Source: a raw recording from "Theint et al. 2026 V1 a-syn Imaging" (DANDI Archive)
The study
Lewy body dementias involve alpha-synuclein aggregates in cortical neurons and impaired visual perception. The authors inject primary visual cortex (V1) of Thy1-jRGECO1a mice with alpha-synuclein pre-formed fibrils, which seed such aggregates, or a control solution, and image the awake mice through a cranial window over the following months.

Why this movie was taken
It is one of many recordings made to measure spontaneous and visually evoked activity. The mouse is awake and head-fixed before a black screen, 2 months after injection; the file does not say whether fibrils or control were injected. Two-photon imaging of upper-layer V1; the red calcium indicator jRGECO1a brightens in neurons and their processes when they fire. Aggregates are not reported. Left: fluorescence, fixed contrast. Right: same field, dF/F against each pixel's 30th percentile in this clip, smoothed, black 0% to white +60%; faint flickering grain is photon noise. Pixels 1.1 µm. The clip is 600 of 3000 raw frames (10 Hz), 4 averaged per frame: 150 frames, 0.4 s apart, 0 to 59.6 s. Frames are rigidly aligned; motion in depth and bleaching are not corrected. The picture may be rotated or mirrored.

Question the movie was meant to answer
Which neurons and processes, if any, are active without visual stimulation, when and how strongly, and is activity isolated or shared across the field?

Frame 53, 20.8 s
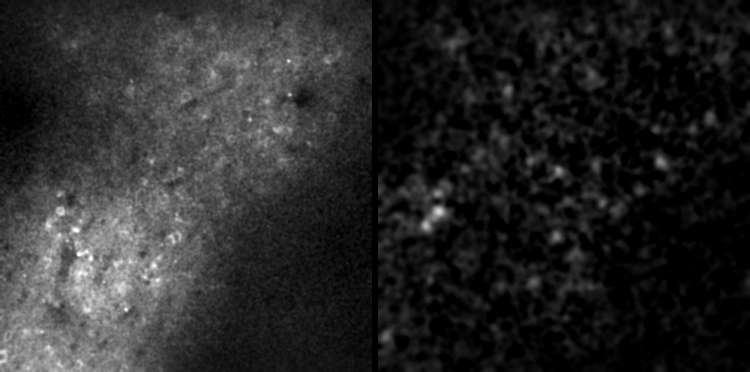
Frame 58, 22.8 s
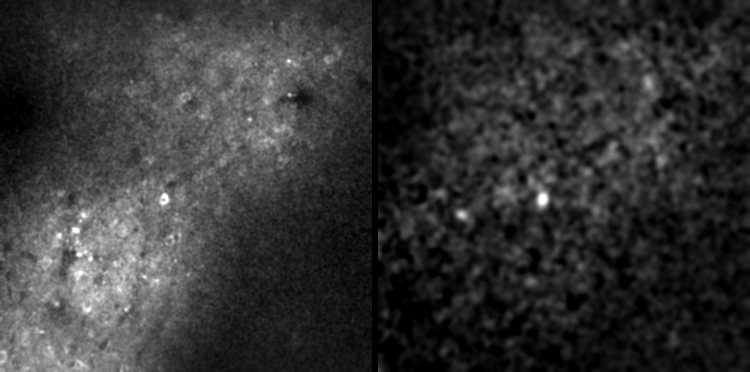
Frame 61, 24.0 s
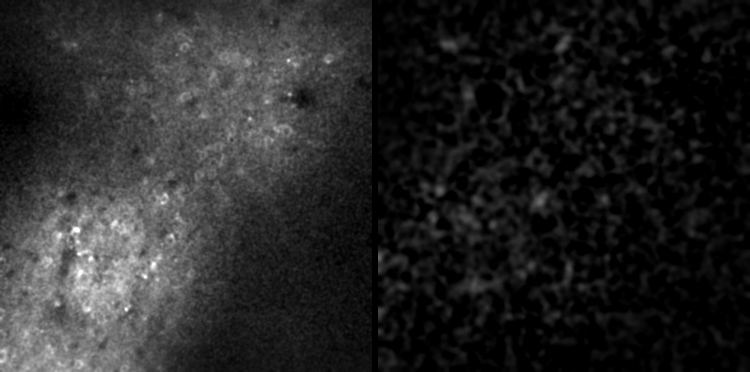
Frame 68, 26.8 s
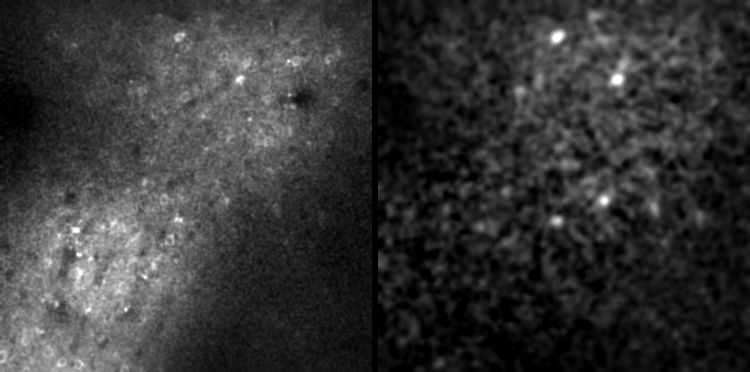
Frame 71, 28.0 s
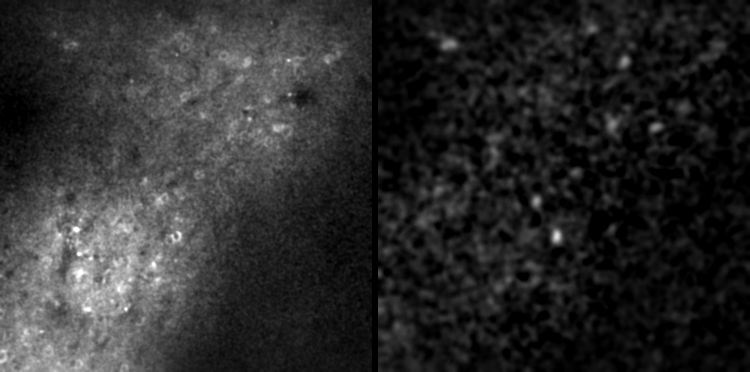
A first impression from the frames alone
Neuropil activity changes sides: different parts of the tissue go quiet at different times. Seen: at 20.4 s neuropil stands above baseline mainly in the bright region while the gap side is almost black. At 22.0 s the upper tissue keeps a signal while the lower tissue is at baseline. At 34.0 s the bright-region side is faintly raised and the gap side dark, and at 54.4 s only the gap side is raised. Inference: neuropil may carry local or travelling domains, not just one field-wide mode. The notes mainly describe shared rises and falls with uneven size. A slow tilt of the brain under the objective could give a similar gradient.

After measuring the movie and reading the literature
Background brain activity tilts across the imaged field
The diffuse glow between neurons in mouse visual cortex mostly rises and falls everywhere together, while a smaller part differs from side to side; this is probably partly local activity, but small movements in depth could not be ruled out, and all six recordings show it.

First, what could not be settled: no z-stack, calcium-insensitive channel or running record exists here, so depth motion remains a serious alternative.

Between the cell bodies of visual cortex lies neuropil, the mesh of axons and dendrites whose calcium signal sums local traffic. The first reader saw it go quiet on different sides at different times. Two of the four frames hold. At 20.4 s the bright tissue is +5.3 % and the gap side -3.7 %; at 54.4 s it is -5.3 % against +2.8 %. The 22.0 s frame is weak, and at 34.0 s every side is below baseline. The right panel hides everything below its 30th percentile and so exaggerates sides, but the differences are present in the left panel.

Most activity is shared: one mode of uniform sign takes 74.5 % of variance, two smooth gradients 6.4 % and 4.7 %, agreeing between pixel halves at r 0.99 or better. All six movies, from four mice, show this structure.

Some of it is probably activity. Bright puncta, possibly the lysosomal deposits described for these lines (identity inferred), do not scale with the gradient as a gain change requires, in 5 of 5 movies tested. Firing somata have raised neuropil nearby relative to far in 4 of 6 movies, and in 5 of 6 after removing focus and motion proxies, though in the main clip only just (0.43 against 0.41). In the one grating movie of this field, lower-left tissue follows the 4 s stimulus cycle far more than upper right.

Several results point the other way. Focus and motion proxies predict 19 % of the main gradient mode. Larger gradients go with poorer template match in 6 of 6 movies. In the better-matched half of frames the soma coupling survives in only 2 of 6. Puncta contrast follows the gradients above chance in 3 of 5. I therefore give local activity about 60 % as the larger part, and depth or tilt about 32 %.

Travel is not shown: the lag is 0.021 s with an interval touching zero. Two other movies of this mouse give 0.07-0.08 s and three other mice none, at 0.4 s a frame.

A correlation falling with distance, here 0.88 to 0.55 over about 490 um, must produce such gradients, and that fall is published for V1 neuropil (PMC5519560). The source preprint could not be read. The observation is partly real, its cause is mixed and unproven, and little is new; nothing links it to alpha-synuclein.

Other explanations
Brain tilt or depth motion as the larger part: about 32 %. For: cross-validated 19 % of the first gradient mode; gradient size rises as template match falls in 6 of 6 movies (r -0.20 to -0.70; main -0.39), though firing would also lower the match; puncta coupling. Against: lateral and differential shifts alone predict none of it in main (R2 <= 0); residual SD in the 48 calmest frames is 2.74 % vs 2.98 %; frames 52 and 56 are among the stillest laterally (5th and 3rd percentile), but frame 137 is at the 69th and frame 52 has a below-median template match.
Hemodynamic occlusion or illumination/gain: about 6 %. Against: puncta slopes; GFP occlusion about 1 % at locomotion onset (PMC12119086) against 3 % residual SD. For: few noisy puncta, and dark vessel-like gaps border the field.
Photon noise or display only: about 2 %. Against: split halves; the effect is in the left panel.
Travelling wave: not supported in main, lag 0.021 s [-0.002, 0.053]. 2 of 6 movies, both of this mouse, show 0.071 [0.022, 0.114] and 0.082 s [0.036, 0.137], the latter under gratings; the three other mice show none. At 0.4 s a frame, regional decay differences would mimic this.
Out-of-focus light: the dim gap side may report haze instead of local neuropil (inference).

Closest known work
Nearest: PMC5519560 (passages read), two-photon OGB and GCaMP6s, L2/3 of mouse V1. Same: neuropil noise correlations are high (about 0.67 in quiet wakefulness) and fall gently with distance (about 11 % at 200 um); neuropil is visually driven. Such a fall produces a dominant shared mode plus weak smooth gradients. Differs: fields of 200-250 um, other indicators, stimulus sessions. Left as new: only a wider field (about 400 um), jRGECO1a, black-screen sessions, and explicit opposite-sided frames.
PMC12119086 (passages read): hemodynamic brightness changes in GFP mice; a rival cause.
PMC6181368 (passages read): jRGECO1a accumulates in lysosomes in these lines; supports puncta as reference, no neuropil gradient in passages read.
PMC5550430 (passages read): widefield standing waves in V1, but in induced epileptiform events.
PMC8632658 (passages read): says spontaneous activity makes propagating waves; averages over the scan box.
PMC8643497 (abstract opening only): alpha-synuclein seeding and cortical dysfunction in vivo; nothing on neuropil gradients seen.

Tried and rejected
Evoked-map match as evidence for a field-specific map: rejected; maps are near-planar (plane R2 0.92; non-planar r 0.27 with the first mode, 0.53 with the second) and other mice match too. Contrast of all structure (slope about 0.6-1.0): ambiguous, since holes scale with calcium too; puncta and holes separated. Puncta chosen by steadiness could bias slopes to zero; repeated by low skewness with injected gain. First soma test, above null in 6 of 6, could be inflated by gain; the gain-invariant repeat gave 4 of 6. Negative puncta slopes on the global signal in other2 (-0.55 [-0.90, -0.31]) are not explained by steady puncta alone and fit defocus. First mask dropped the bright core; replaced. Excerpting and averaging: 60 s of 300 s and 0.4 s frames were seen, so brief motion is blurred, rates for the session are unknown and lags are poorly resolved; rigid alignment of averaged frames cannot remove tilt. No disease claim was testable.

